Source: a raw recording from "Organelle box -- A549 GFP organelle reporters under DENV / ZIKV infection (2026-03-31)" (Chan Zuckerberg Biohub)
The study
Live A549 human lung adenocarcinoma cells, each well carrying one GFP-tagged organelle marker, were filmed uninfected or with Dengue or Zika virus. For this marker there are 17 uninfected fields (wells A2, B2), 9 Dengue (C2) and 9 Zika (D2). Fields of one well may overlap and are not independent replicates.

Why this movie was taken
It is one uninfected control field in a collection comparing organelles across conditions; nobody chose it for what it shows. Left, grey: GFP-tagged TOMM20, marking the mitochondrial outer membrane, spinning-disk confocal, a maximum projection that may not span the cells' whole depth, gamma 0.7, brightest parts may saturate. Right, grey: label-free phase reconstructed from brightfield, one plane, same field. There is no nuclear, membrane or infection channel. 0.352 µm per pixel. Only four frames, at 0, 6, 12 and 18 h after the first frame; cells can move, divide or detach unseen between them. Contrast is fixed; bleaching, drift and focus are uncorrected. No virus was added to this well; filming began a few hours after virus was added to the infected wells.

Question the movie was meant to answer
What do the mitochondrial marker and the cells look like over 18 h without virus, as a baseline for the infected wells?

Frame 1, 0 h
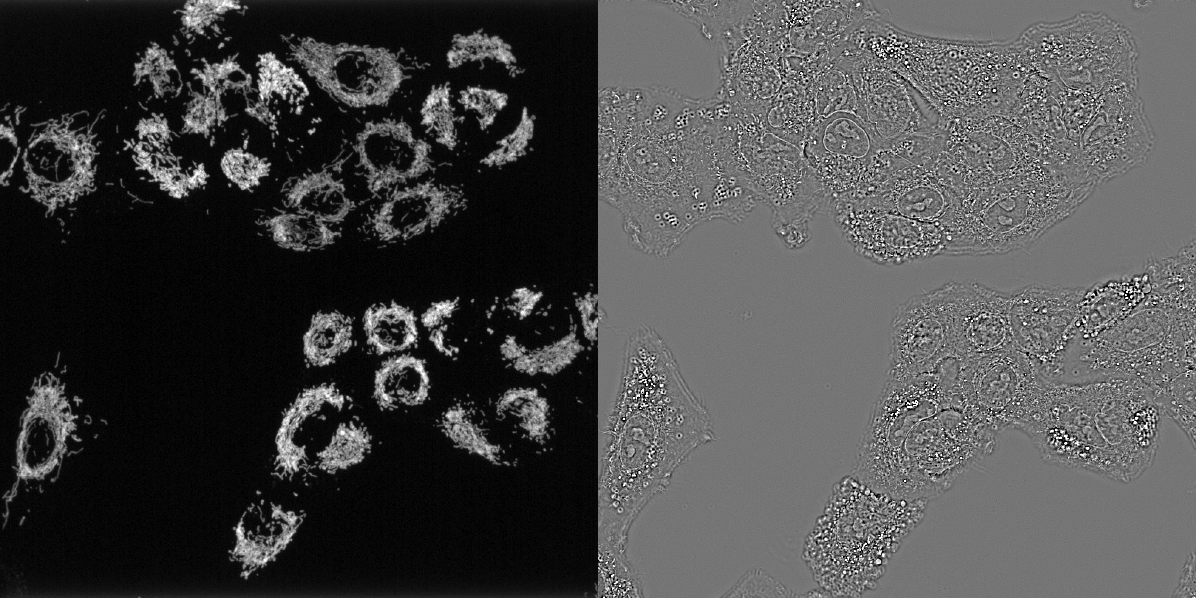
These A549 cells, a lung adenocarcinoma line that grows as epithelial islands, maintain a mitochondrial network that is constantly remodelled. TOMM20 is a receptor of the outer-membrane import complex, so the GFP tag outlines whole mitochondria but does not report their membrane potential or respiration. In other work, mitofusins and OPA1 fuse mitochondria, DRP1 divides them, and motors move them along microtubules. Dengue and Zika have been reported to shift this balance, toward elongation or fragmentation depending on the study; this field shows what uninfected cells do over 18 h.

At the start, the cells are spread and attached in two islands, with a separate cell nearby, and phase shows intact nuclei with nucleoli. Their mitochondria gather around the nuclei as rings or one-sided crescents, leaving the thin outer cytoplasm sparsely occupied, probably because microtubules converge near the nucleus. Some spread cells extend long, separate filaments outward, while others hold short, densely packed mitochondria, so shape already varies without virus. TOMM20 signal also differs between neighbours, perhaps through tag expression or mitochondrial packing and depth. Several cells are full of refractile granules, possibly lipid droplets, lysosomes or lamellar bodies. No cell is clearly in mitosis or dying.

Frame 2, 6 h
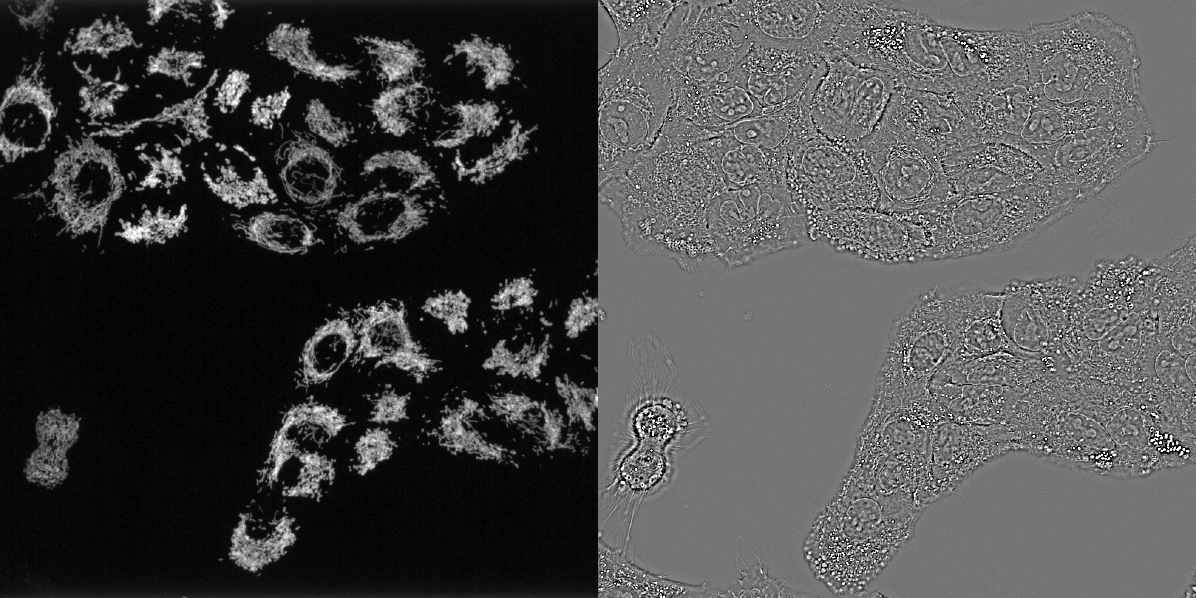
The isolated cell is dividing: where one spread cell lay at 0 h, two rounded lobes now meet at a waist, with thin retraction fibres still running to the substrate. This fits cytokinesis under way, when an actomyosin ring is pinching the cell, but division is not finished: the TOMM20 signal is about 10 µm across at the waist against about 15 µm in each lobe, and mitochondria run through it. In HeLa cells, mitochondria are drawn toward the furrow after anaphase begins (PMC3749163). Each lobe holds half of the TOMM20 signal, so each future daughter is set to inherit a similar share. In other work, CDK1-phosphorylated DRP1 fragments the network early in mitosis (PMC3542011); here the rounded cell is too thick to tell fragmentation from crowding.

In the islands, cells have moved and packed together, and the upper island's left side now holds more cells, by migration, unseen divisions or both. Inside that island one thick-edged outline encloses two adjacent nuclei, with two compact, bright mitochondrial masses beside them: possibly recent daughters, or one binucleate cell. Elsewhere a cell draws its mitochondria into a long strand between neighbours. Filamentous rings and short, dense clusters still coexist, so mixed morphology is part of the uninfected baseline.

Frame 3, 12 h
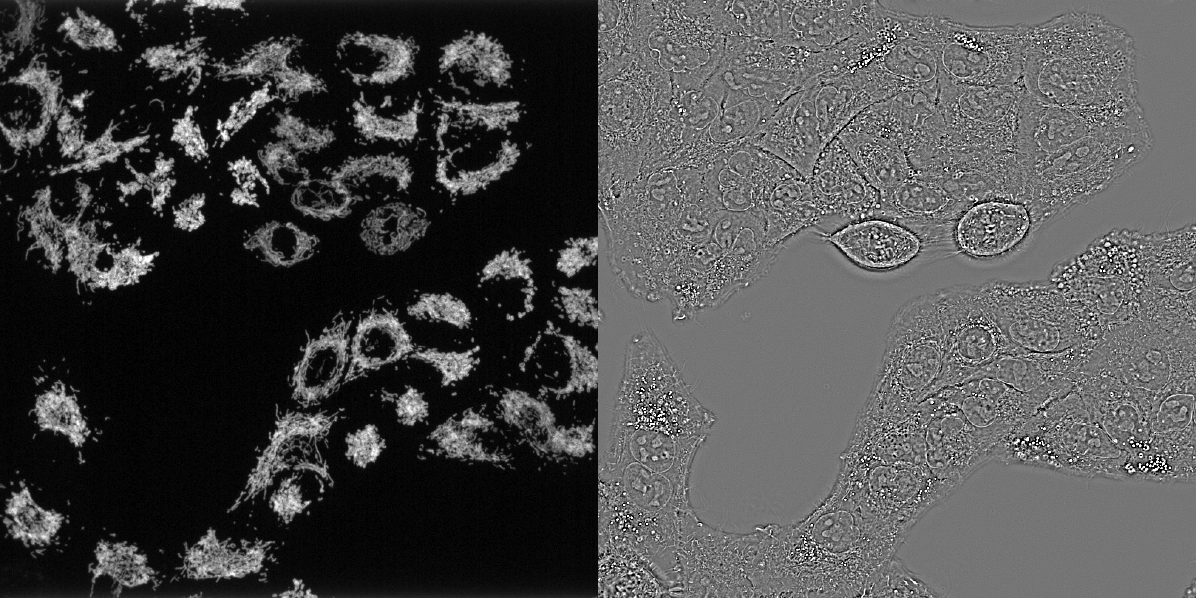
Two cells at the upper island's margin have rounded up and are in, or entering, mitosis, with retraction fibres marking where they let go of the substrate. The more rounded one is probably in metaphase: coarse chromosome-like bodies form a bar across its middle, and mitochondria fill the cytoplasm on both sides but leave a matching gap there. Its neighbour still has tapered ends and shows rod-like clumps without a clear nuclear rim or ordinary nucleoli, in an oval that mitochondria surround, so late prophase or prometaphase is likely. With no DNA label, phase alone supports these stages. Both cells keep visible mitochondrial threads, so mitotic fragmentation, expected from other work, is not complete here. Both also look dimmer than most neighbours, probably because rounding spreads the mitochondria through more depth.

The division seen at 6 h has probably finished: flat, spread cells with two adjacent nuclei lie where the rounded pair sat, and the retraction fibres are gone. Their mitochondria form two clusters on opposite outer sides of the nuclei, as if each daughter rebuilt its own network, though identity across six hours is inferred. These cells now join others along the bottom, and the lower island's tip connects to them around a smooth, concave edge, perhaps held by tension in cortical actomyosin. Elsewhere filamentous and short, dense networks still coexist, without an obvious field-wide shift.

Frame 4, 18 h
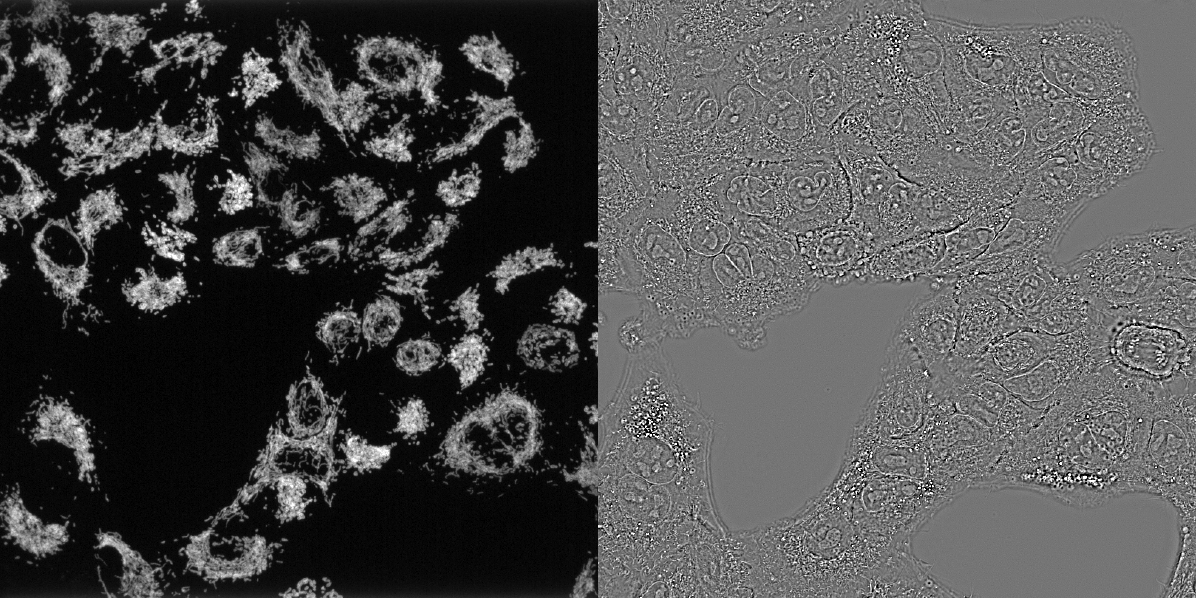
A cell in the lower island is probably in anaphase: inside its rounded, thick edge, two bars of chromosome-like texture lie roughly 10 µm apart, with a smoother, faintly striated zone between them, as expected when a spindle has pulled sister chromatids apart. Its mitochondria are mostly short rods and threads around the spindle region, with dark gaps where the chromosomes and part of the interzone lie, so chromosomes and spindle probably exclude them. Phase gives the stage here, since DNA is not labelled.

The two rounded cells at the upper island's margin are gone, and flatter, tightly fitted cells with several closely set nuclei now fill that edge. This fits completion of both divisions and respreading of the daughters, although neighbours have moved and the lineages cannot be traced.

The two islands have grown together, narrowing the open space between them to an enclosed gap with smooth, curved edges. Spreading and migration probably drove this, with divisions adding cells; lamellipodia and new cell-cell contacts are the likely machinery, though neither is labelled. Where cells pack closer, mitochondria follow their shapes: a few neighbouring cells hold small, round networks reaching over the nuclei, perhaps because the cells are taller or newly divided. Long filaments and bright, beadlike clusters persist side by side, so the 18 h baseline includes growth, division, crowding and mixed mitochondrial shapes without a field-wide collapse or elongation.

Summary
A549 cells keep their mitochondria as a remodelling network around the nucleus, probably shaped by fusion, fission and microtubule transport. TOMM20-GFP shows where this network lies and its shape, not its respiration. At 0 h two islands and a separate spread cell carried perinuclear rings, crescents, long filaments and short dense clusters. By 6 h the separate cell had rounded and was pinching in two, with TOMM20 signal shared equally between the lobes. By 12 h flat cells with two adjacent nuclei occupied that site, while two cells at the upper island's margin had rounded, one probably in metaphase and one probably in prophase or prometaphase, with threadlike mitochondria kept outside the chromosome region. By 18 h that margin was flat again with several closely set nuclei, the islands had joined, and a lower-island cell was probably in anaphase. Migration, spreading and division probably closed the sheet together: cells covered about 57% of the field at first and 78% at the end. No cell clearly died, though a cell could have been lost unseen between frames.

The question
The movie answers partly. Without virus, cells stay attached, keep dividing (probable mitotic cells at 6, 12 and 18 h) and crowd into a joined sheet. TOMM20 remains mainly perinuclear, with filaments and short dense clusters coexisting in all four frames, no field-wide collapse, fragmentation or elongation, and a mean brightness within mitochondria steady to about 3%. Rounded cells with dim, redistributed mitochondria can simply be mitotic, so mitosis and crowding must be matched before comparing wells. One field with six-hour gaps cannot give division rates, follow most cells or measure mitochondrial dynamics. It shows no infected cells, so any virus effect needs the other wells and fields.

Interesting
1. The presumed daughters at 12 h refill nearly the outline their mother held at 0 h, including its pointed top and side corner. In other cultured cells, retraction fibres act as a memory of the mother's footprint and guide respreading (PMC7614879); fibres at 6 h fit that, but the cause is not tested here. Film paxillin through mitosis and cut the fibres by laser.

2. Those cells hold mitochondria on opposite outer sides of their adjacent nuclei at 12 h and still at 18 h. In human cells Miro and Cenp-F carry mitochondria toward the daughter periphery at the end of mitosis (PMC4538849), which could set this up; free space could also set it. Confidence is low from one pair; track many divisions with labelled centrosomes, with and without neighbours, and with Cenp-F depleted.

3. Mitotic cells at 12 h keep visible mitochondrial threads, although mitochondria are reported to fragment on mitotic entry (PMC3542011). A549 cells may fragment only partly, or short pieces may line up as threads in projection. Confidence is moderate for the appearance, low for the cause; take three-dimensional stacks every few minutes with a DNA label and phospho-DRP1 staining.

